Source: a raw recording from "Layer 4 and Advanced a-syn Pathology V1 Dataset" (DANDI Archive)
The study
Alpha-synuclein preformed fibrils, which seed Lewy-like aggregates, were injected into mouse primary visual cortex (V1), and neuronal calcium was imaged there in living mice: layer 4 at 3-6 months after injection, and another mouse line at an advanced stage.

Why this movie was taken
It is one of many recordings collected to follow neuronal activity after injection, and was not chosen for what it shows. It is a spontaneous activity run in live Scnn1a-Cre:GCaMP8s mouse 1271, 4 months after injection; the file does not say whether this mouse got fibrils or was a control. Two-photon imaging shows GCaMP8s, a calcium indicator mainly in layer 4 excitatory neurons; it brightens when they fire and does not label aggregates. Left: fluorescence, fixed contrast. Right: same field, rise above each pixel's 30th percentile in this clip (dF/F), black 0% to white +124%; fine speckle is noise, embossed edges are tissue motion. 150 frames, 0.4 s apart, 0-59.6 s, each averaging 4 raw frames (10 Hz), so faster events are blurred. The clip is raw frames 283-882 of 3000. Frames were rigidly aligned (up to 3 px) and smoothed; bleaching is uncorrected. Spatial scale not recorded; the view may be rotated or mirrored.

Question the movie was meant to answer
Without a stated stimulus, which cells in this field change in calcium signal, when, how often, and separately or together?

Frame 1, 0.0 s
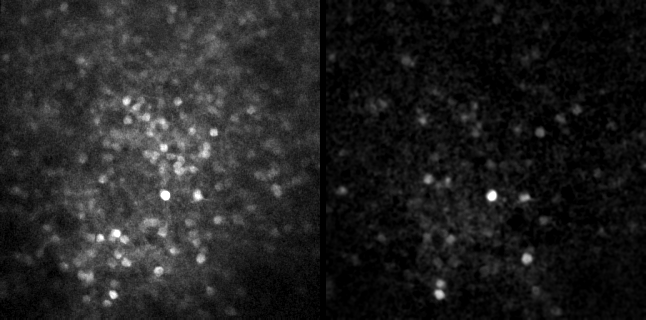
The field is a patch of layer 4 in V1 of a living mouse, where Scnn1a-Cre drives GCaMP8s mainly in excitatory neurons, the main cortical recipients of visual input from the thalamus. When such a neuron fires, voltage-gated channels admit calcium, GCaMP8s binds it and brightens, and pumps and buffers then return it toward rest. These cells also excite each other and are restrained by inhibitory neurons that are not labelled here, so without a stated stimulus their firing can reflect recurrent drive, thalamic input or the animal's arousal. The recording asks which cells fire, how often, and whether they do so together; alpha-synuclein pathology could alter that balance, but this mouse's treatment is unknown and aggregates are not labelled.

At this moment activity is sparse. Dozens of somata are visible by resting fluorescence, densest through the middle of the field, yet only a handful stand well above their own baseline. One central neuron exceeds the top of the dF/F scale, probably from a recent burst; a cell beside it, one below, and a close pair farther off are moderately raised. Many bright somata show almost no rise, so their brightness probably reflects indicator level or resting calcium. A single frame cannot say whether the raised cells began firing together.

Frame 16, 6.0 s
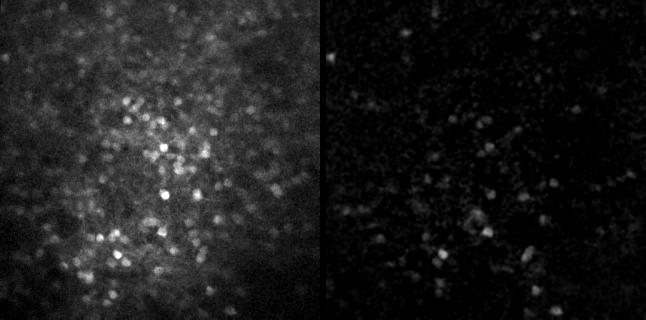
Activity passes from one small set of layer 4 neurons to another rather than sweeping the field. The central neuron stays off the dF/F scale through 1.6 s, is still near the top at 3.2 s, and only reaches a weak signal by 6.0 s. GCaMP8s usually falls within about a second after a brief event, so this slow decline probably means that firing tapered off or that a large calcium load cleared slowly. The close pair also fades, its lower member first.

Meanwhile other cells switch on. A neuron low in the left cluster is raised by 3.2 s and stays up. The neuron just below the central one rises in two steps, to a moderate level at 2.4 s and then off-scale by 4.0 s. Two cells near the lower edge climb from weak signals in that same second step, 3.6-4.0 s; all three then fall more slowly than they rose, as expected for bursts. Their joint onset could reflect shared input or chance. The diffuse neuropil signal, from many axons and dendrites, drops after 4.0 s, suggesting weaker summed local activity, though focus drift could contribute.

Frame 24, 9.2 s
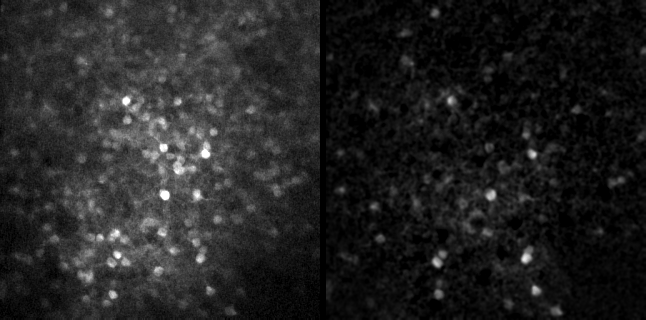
Layer 4 continues to recruit neurons one or a few at a time, but from about 8.0 s a broader, weaker rise joins in. At 7.6 s a cell near the lower edge, already slightly raised, brightens sharply, and a cell right of the centre switches on in the same frame. The first then fades while the second stays up, so any shared trigger did not give them the same firing duration. In the left cluster, the neuron active since 3.2 s peaks near 7.2 s and declines as its immediate neighbour strengthens, showing that touching cells can follow separate time courses.

By 8.8-9.2 s a weakly raised neuron near the centre brightens again and one higher in the field comes on. The neuropil rises with them around many somata that stay dark, which probably reflects increasing activity in labelled axons and dendrites, perhaps from common input or arousal. A small focus shift could add to this diffuse rise but would not easily explain such cell-specific jumps.

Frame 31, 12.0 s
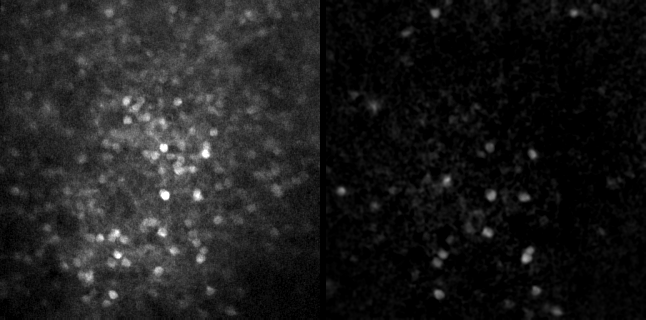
Layer 4 activity stays sparse and cell-specific, and the broad rise that began near 8 s subsides without recruiting most somata. The neuropil weakens between 9.6 and 12.0 s and the neuron higher in the field fades, while several somata keep firing or hold a calcium load.

The clearest event is the return of the neuron beside the central one, which was strongly raised at the start and had gone almost quiet by 8.8 s. It switches on again at 9.6 s, is strong by 10.0-10.4 s and then declines. A thin process, probably a dendrite lying in the focal plane, brightens with its soma and fades from view by 12.0 s. Back-propagating spikes opening dendritic calcium channels could explain this, though synaptic input may contribute. The neuron below the central one also fires a second burst, peaking at 10.8 s.

A nearby neuron that was already active peaks at 10.4 s and dims by 11.2 s. This near-coincidence may reflect shared input, but it is weak evidence. Other cells come up separately: one far away near the upper edge appears by 10.8 s, when a cell above the central group also strengthens.

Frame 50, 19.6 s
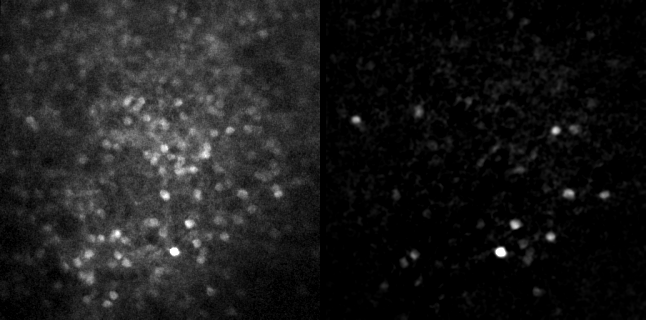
Layer 4 almost completely replaces its active set within about two seconds, just as the tissue begins to move more. Around 14.4 s the neuron with the visible process brightens again, process included, and a neuron above it also strengthens. This repeat soma-process pairing supports a dendrite invaded by the cell's own spikes. Neuropil in the left-central field swells weakly, then fades after 16.0 s.

A lower-edge cell fires again at 16.8 s, and by 17.2 s two lower neurons have gone from baseline to off-scale. Fine processes radiate from one, probably its dendrites during a strong burst. It is still off-scale at 19.6 s, while its partner dips at 18.0 s, returns off-scale at 18.8 s and then eases, probably through separate firing.

From 16.8 to 18.4 s the earlier cells fall almost together as cells at the right and far left come up; of 13 sites active at 16.0 s, one is still active at 19.6 s. Tissue jitter, very low until now, rises over the same frames and the fine texture outside somata changes. Running or arousal could switch the population, though in other V1 recordings layer 4 excitatory cells were largely unresponsive to running in darkness (PMC5030095). Behaviour can also shift the focal plane by microns (PMC7318612), which would dim faint cells together. Quiet somata keep nearly the same shapes, so any shift was slight and cannot explain the off-scale jumps.

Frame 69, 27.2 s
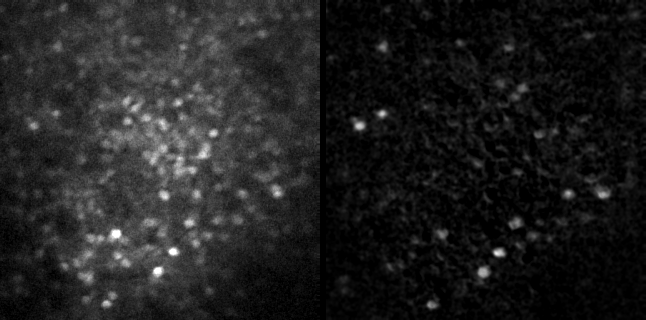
Layer 4 now keeps part of its active set going while adding neurons singly, with some cells returning after a dip. The lower neuron that burst near 17 s stays off-scale through 23.2 s, dips a little around 25.2 s and is off-scale again by 26.4 s, too long for one brief event, so it probably keeps firing. Its partner in that burst fires again at 20.8-21.2 s and 22.4 s and then falls almost to baseline by 25 s. A third cell, just above and right of the first, is weak at 20.8 s and recovers by 22.0-23.2 s, probably through renewed spiking. Another neuron just below climbs between 23.2 and 24.4 s, dims at 26.0 s and is strong again at 27.2 s, suggesting separate bursts.

Close neighbours also trade activity. A right-hand neuron peaks at 22.4-23.2 s, then the cell beside it switches on and peaks at 24.8 s as the first fades. At the far left, signal passes after 24.4 s to what is probably an adjoining soma, and a third cell nearby joins by 26.0 s.

Neuropil is very low at 20.8 s and later rises weakly and patchily, with no field-wide recruitment. Streaks at 27.2 s indicate motion, making faint changes there uncertain.

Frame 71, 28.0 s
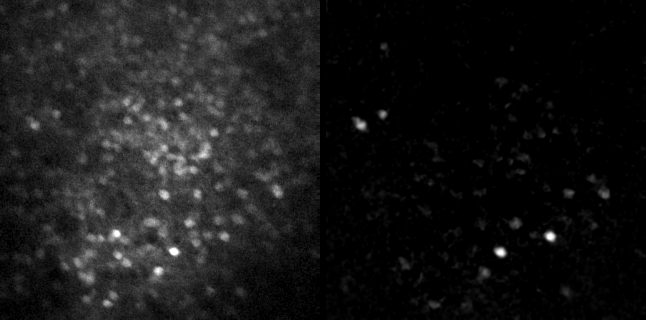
Layer 4 brings back a neuron that had gone quiet while summed activity around it falls. The lower-right cell that first burst near 17 s as the partner of the sustained lower neuron, and had been near baseline for about two seconds, is moderately raised at 27.6 s and off-scale by 28.0 s. This two-step climb suggests a new burst in which spikes kept adding calcium faster than it was cleared. The sustained neuron to its lower left also brightens to the top of the scale, but was already active, so this time the two did not start together.

Other lower cells fade over the same 0.8 s, as do the right-hand pair, while the two far-left neurons stay strong. The neuropil signal falls by about a tenth nearly everywhere by 28.0 s. Less firing in labelled axons and dendrites could cause this, but the drop is field-wide and follows motion at 27.2 s, so a focus shift could also dim many cells at once. The new burst runs against that trend, making it the most secure event here.

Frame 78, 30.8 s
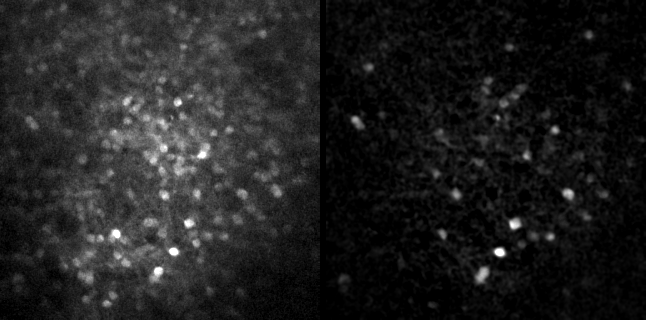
Layer 4 activity spreads to more neurons, still mostly at separate times, while the burst that began by 28.0 s ends. That lower-right neuron stays near the top of the scale through 28.8 s and is much weaker by 29.6 s, as expected if firing slows and calcium is cleared. The strong neuron to its lower left dips at 28.8 s but is off-scale again by 29.6 s and remains so, suggesting renewed spiking rather than one slow decay. Below it, another cell peaks at 28.8 s; as it fades, signal extends into what is probably an adjoining soma.

Other cells follow different courses: one just above climbs gradually to a strong level by 30.8 s, whereas the right-hand neuron rises sharply by 29.6-30.0 s and then holds.

At 30.8 s neuropil rises across much of the field and several central and upper somata strengthen with it. Shared input or arousal could contribute, but a single frame cannot exclude a small focus shift.

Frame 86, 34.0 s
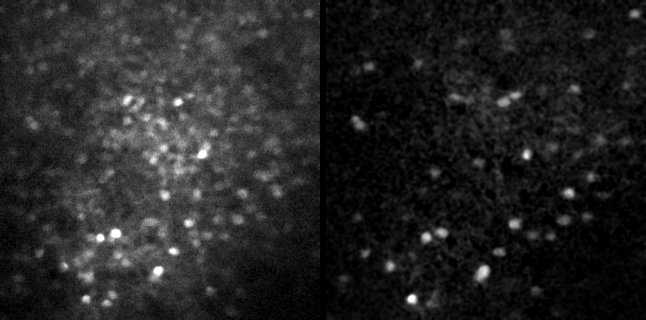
Layer 4 enlarges its active set through a cluster of onsets and then adds cells singly. The number of clearly raised sites goes from about 14 before 30.8 s to more than 20 by 31.2 s and about 30 by 34.0 s. Between 30.8 and 31.6 s a neuron right of the central group and one near the lower edge both reach the top of the scale, and a left-cluster cell strengthens with them, as the neuropil peaks at 31.2 s. Shared input or arousal could produce this, though tissue motion makes the faintest additions uncertain. The first two then stay strong to 34.0 s, so spikes probably keep adding calcium.

The left-cluster cell holds a plateau from 32.4 to 33.2 s, with a thin process, perhaps a dendrite, faintly visible. As it eases, a cell about two soma widths away rises from a weak signal at 33.6 s to a strong one at 34.0 s.

The neuron off-scale at 30.8 s stays near the ceiling through 32.4 s and then loses about half its signal by 33.2 s, as expected when firing stops, while the paired-soma site below it regains strength. A small upper group, including two touching cells, strengthens gradually and holds. The neuropil rise subsides by 32.0 s, then returns unevenly by 34.0 s.

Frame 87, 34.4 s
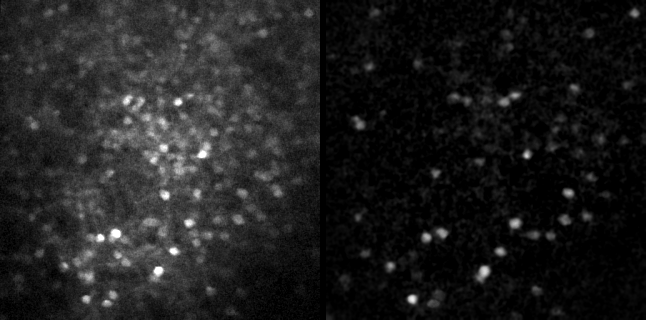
Layer 4 keeps essentially the same neurons active over this 0.4 s, while the weak neuropil rise noted at 34.0 s falls away across most of the field. The cell near the lower edge, the right-hand neuron and the lower paired-soma site stay strongly raised. The touching upper pair and the central neuron dim slightly, a change too small to separate from the falling background. No neuron makes a clear jump.

The contrast between soma and neuropil is informative. At 34.0 s several somata with bright resting fluorescence, including two below the central group, appeared as dark gaps in the raised neuropil, so they did not share its rise. As the neuropil drops, those gaps merge into the dark surroundings. This fits a brief pulse in labelled axons and dendrites that left many cell bodies quiet, and argues against a uniform brightness change. A small focus shift remains possible.

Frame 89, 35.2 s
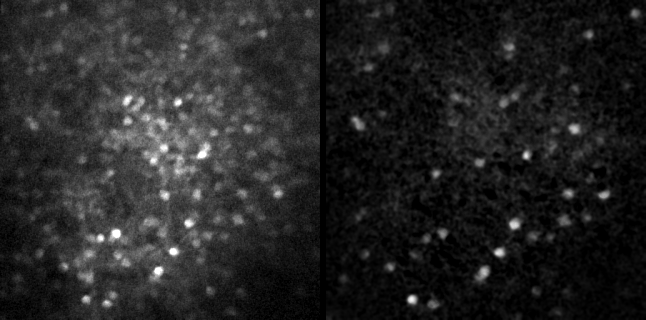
Layer 4 recruits two right-hand neurons almost together while other cells wind down. One lies to the upper right of the central group and the other beside the strong right-hand cell. The first climbs in two steps, moderate at 34.8 s and strong by 35.2 s; the second makes nearly all of its rise by 34.8 s and then holds. The lower neuron that fell quiet after 32.4 s also fires again over the same frames, and a cell left of the centre brightens briefly at 34.8 s. Shared input is possible, but a coincidence of a few cells at this sampling is weak evidence. A cell left of the central neuron strengthens only at 35.2 s, so it did not rise with them.

Over the same 0.8 s the touching upper pair and the two active cells in the left cluster fade, probably as their firing slows, while the bright cell near the lower edge holds.

Neuropil recovers at 34.8 s, strongest in the upper centre and right, then by 35.2 s is concentrated more to the upper left of centre. Opposite changes among somata make a focus shift alone unlikely, though it may contribute to this diffuse signal.

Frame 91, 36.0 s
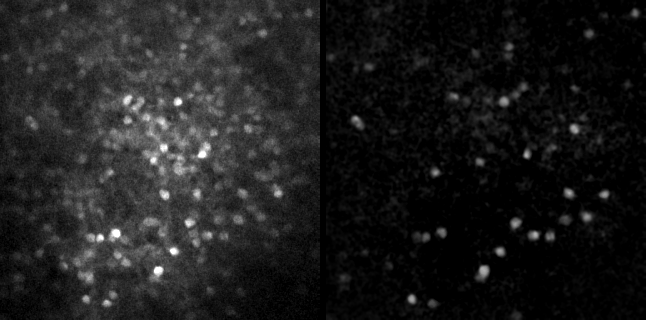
Layer 4 recruits a local group of lower-right neurons within 0.8 s, but not all at the same moment. Two cells that are weakly raised at 35.2 s, one below and right of the strong lower neuron and one farther right, climb clearly by 35.6 s and stay strong. A third, immediately beside the first, is almost lost in the background at 35.6 s and switches on only by 36.0 s. This clustering could reflect shared or recurrent input reaching threshold at different times, though chance remains possible.

In the touching upper pair, one member regains strength while its partner weakens, so its fade by 35.2 s was only a dip, probably ended by renewed spiking. A left-cluster cell also emerges beside an already active neighbour.

Neuropil falls across most of the field, leaving a weak patch in the upper centre, and several active somata dim modestly, including the one near the lower edge. Reduced summed activity or a focus shift could cause this, but the new somatic rises run against it.

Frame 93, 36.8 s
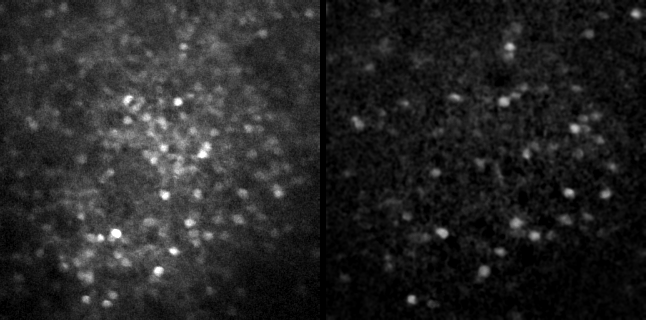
Layer 4 lets part of the lower-right group fall quiet while an upper neuron strengthens and neuropil rises across almost the whole field. In that group, the late-starting third cell and the one farther right are weak by 36.8 s, whereas the first still holds a moderate signal. Their clustered onset therefore led to different firing durations, even if some input was shared.

The upper neuron climbs over both steps, with weaker signal just below it, probably from an adjoining soma. In the left cluster, one cell dims at 36.4 s and is strong by 36.8 s as its two neighbours fade, probably through renewed spiking.

The neuropil rise comes mostly in the last 0.4 s, and several weak somata appear around the strong right-hand neuron. Common input or arousal could drive this, but a nearby central soma also changes shape and a thin streak appears beside it, so a focus shift may contribute and those faint cells are uncertain.

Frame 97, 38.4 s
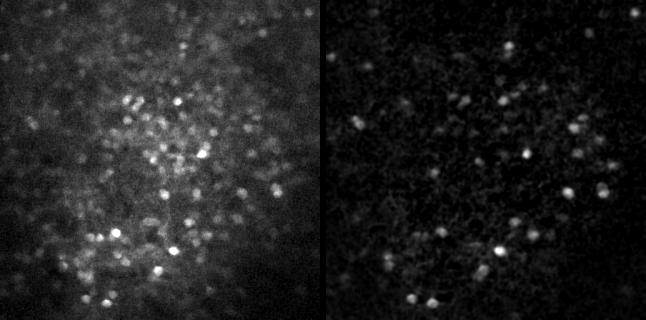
Layer 4 keeps a small set of neurons firing as the broad neuropil rise of 36.8 s subsides. A neuron right of centre goes from a moderate to a strong signal by 37.2 s and stays near the top of the scale. A lower neuron brightens in the same step, eases at 37.6 s, then climbs off-scale by 38.4 s, so renewed spikes probably add to calcium not yet cleared. The lower member of the right-hand pair rises with them. Their shared first step could reflect common input, but their later courses differ.

In the right-hand pair, the lower member peaks at 37.2-38.0 s and then dims, and the weaker signal just above it peaks and falls at the same time. These somata touch, so light from the brighter one may explain part of that match. Near the lower edge, a faint cell becomes strong over about 1.6 s while the bright cell to its left holds its level, so one did not replace the other. The lower-right cell that started late at 36.0 s returns only briefly at 37.6 s.

Neuropil falls unevenly, to roughly half its rise by 38.4 s. Less summed firing or a focus shift could explain that, but the off-scale lower neuron runs against it.

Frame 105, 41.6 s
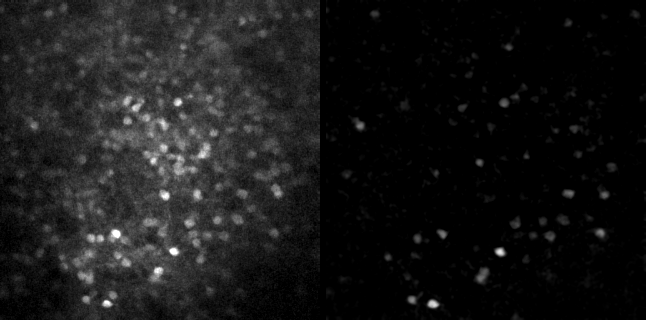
Layer 4 winds down many neurons while a few sustain or restart firing, and then the whole field dims sharply. The lower neuron stays off-scale through 40.4 s and eases only partly by 41.6 s, so repeated spikes probably keep replacing cleared calcium. The lower-edge cell that had been faint at 36.8 s joins it, off-scale from 39.6 to 41.2 s. The cell right of the central group and the strong right-hand neuron both fade over about 3 s, the first reaching a weak signal by 41.6 s.

Other cells follow their own timing. A left-cluster neuron is strong only at 39.2-40.0 s, the far-left site peaks at 40.0-40.4 s, and the lower paired-soma site fades before returning by 41.2 s. A lower-right cell also emerges at 41.2 s and persists.

At 41.6 s neuropil is almost absent from the dF/F view. Raw brightness falls by about 9% in one step, almost equally everywhere, and bright but silent somata lose nearly as much as the tissue around them. That evenness is better explained by motion, focus or a brightness change than by axons and dendrites falling silent; the active somata outlast it because their rises are much larger.

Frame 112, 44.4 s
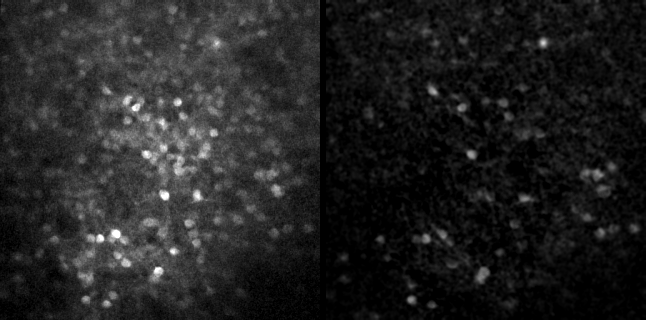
Layer 4 ends the two bursts still running and then recruits a new, scattered set of neurons as neuropil recovers. The lower neuron and the bright cell near the lower edge stay strong through 42.0 s and are weak by 43.2 s, probably because spiking slows and calcium is cleared. Meanwhile a far-right neuron jumps by 42.0 s, peaks by 42.4 s and then fades, while two somata near it emerge only later.

By 43.6 s, after a quiet background at 43.2 s, cells left of centre, right of centre and higher in the field rise within about one frame of each other. The right-of-centre soma is the neuron whose process lit up near 10 and 14 s and which had been almost silent since 18 s; the process, probably a dendrite, brightens with it again. A compact source near the top peaks at 44.0 s with faint radiating processes, so it may be a small part of a cell just out of focus.

Their near-joint rise with neuropil could reflect shared input or arousal. The fine tissue texture also moves part of the way back toward its pattern before 17 s, so a change in focus may help that early neuron reappear and others fade. Streaks in the lower left at 44.0-44.4 s could be active processes or motion.

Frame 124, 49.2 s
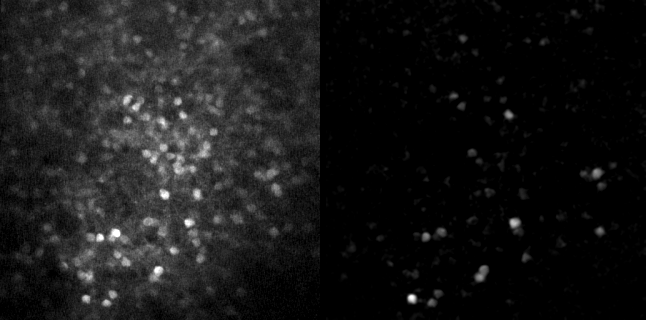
Layer 4 fires widely separated neurons close together, then other cells take over. Three cells, one near the top, one above the central group and one at the lower edge, are weak or moderate at 45.2 s and at or near the top of the scale by 46.0 s. Shared input could time such distant bursts, but three cells are few enough for chance, and their durations differ: the top and lower-edge cells begin to fade after 47.2 s, while the upper-central one stays near the top of the scale through 48.4 s, probably by continued spiking. A cell near the centre joins briefly at 46.4 s.

As the lower-edge cell declines, a cell about two soma widths to its left recovers at 47.6 s and is off-scale by 48.0-48.4 s. The lower paired-soma site, weak at 46.0 s, is strong again by 47.6 s, and a neuron above and right of it switches on by 48.4 s. A faint process, perhaps a dendrite, trails from the top cell at 47.6 s.

Neuropil almost vanishes at 49.2 s while active somata persist. Brightness drops by about a tenth across the field, more toward the lower half, and silent bright somata dim too, so motion, focus or a brightness change probably accounts for much of it.

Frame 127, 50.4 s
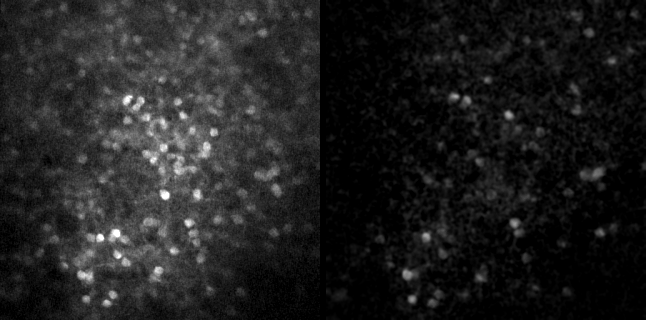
Layer 4 lets its strongest bursts decay while neuropil recovers over about 0.8 s and new cells join at staggered times. The lower-edge neuron and the lower paired-soma site fade, the latter mostly by 49.6 s, as expected when spiking slows and calcium is cleared.

Adjoining cells keep trading activity. The strong neuron above and right of that site weakens gradually while the soma touching it rises by 50.0 s, then eases. In the left cluster, one cell holds as its neighbour fades and another just below emerges. In a pair at the upper left, separate from the touching upper pair active near 34-36 s, one member strengthens by 50.0 s and its partner follows at 50.4 s. A lower-left neuron also climbs from faint at 50.0 s to strong at 50.4 s.

Two upper-right somata appear as neuropil spreads, so shared input or arousal may contribute. Recovery across the field could equally mean that focus or brightness returned after the 49.2 s dimming, but fading somata argue against that alone.

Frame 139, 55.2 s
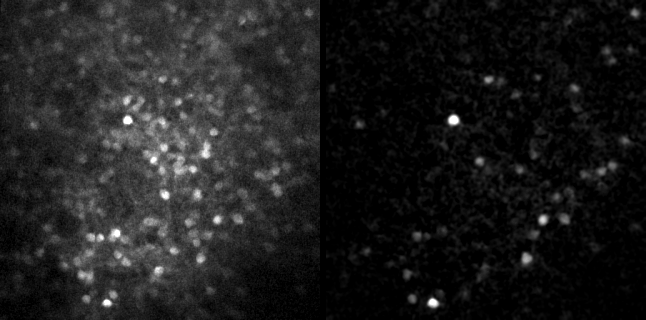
Layer 4 concentrates its strongest activity in a few neurons while much of the earlier set and the diffuse neuropil go quiet. The left-cluster cell peaks around 51.2 s and is almost gone by 52.8 s; the lower-left neuron outlasts it slightly, and the upper pair fades too, probably as firing stops and calcium is cleared.

A lower-edge neuron jumps from weak to off-scale between 52.0 and 52.8 s and stays there through 55.2 s, probably through repeated spiking. The neuron just below the upper pair is barely raised at 54.4 s and off-scale at 55.2 s, so these two bursts are clearly not synchronous.

Two neighbouring lower-right cells emerge together around 52.0 s, but the right one leads at 53.6 s and the left by 54.4 s. Shared input could explain their common onset, with separate spiking afterward. A cell below them strengthens only by 55.2 s. These jumps occur against weak neuropil, so a general brightness change cannot explain them.

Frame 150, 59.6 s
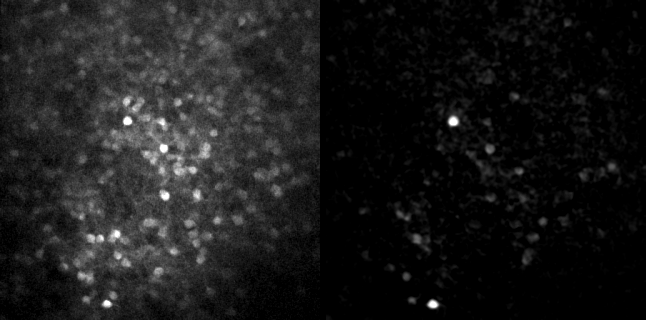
Layer 4 ends the clip with two neurons still bursting while most of their recent companions wind down. The neuron below the upper-left pair stays off-scale throughout, over 4 s, so repeated spikes probably keep replacing cleared calcium. The lower-edge neuron eases between 56.0 and 57.2 s and is off-scale again by 57.6 s, suggesting renewed firing. Its left neighbour jumps to off-scale by 56.0 s, peaks again at 57.6 s and then fades. At 56.4 s several cells in the upper centre and one right of centre brighten together as neuropil rises, so common input or a brightness change could contribute. In the left cluster, one cell is raised at 56.0-56.4 s and another just left of it at 56.4-56.8 s. The lower-right cells decay gradually, and a central soma rises modestly by 59.6 s.

The neuropil rise is brief. At 58.0 s the whole field dims evenly by about 7%, which fits motion, focus or brightness better than lost firing, and streaks make faint final changes uncertain.

Across the minute, neurons mostly fire in sparse, staggered bursts, many of them repeatedly, and most of the active set changed near 17 s and again near 42 s. Brief shared onsets occur, but no field-wide synchrony, and nothing here separates pathology from normal activity.

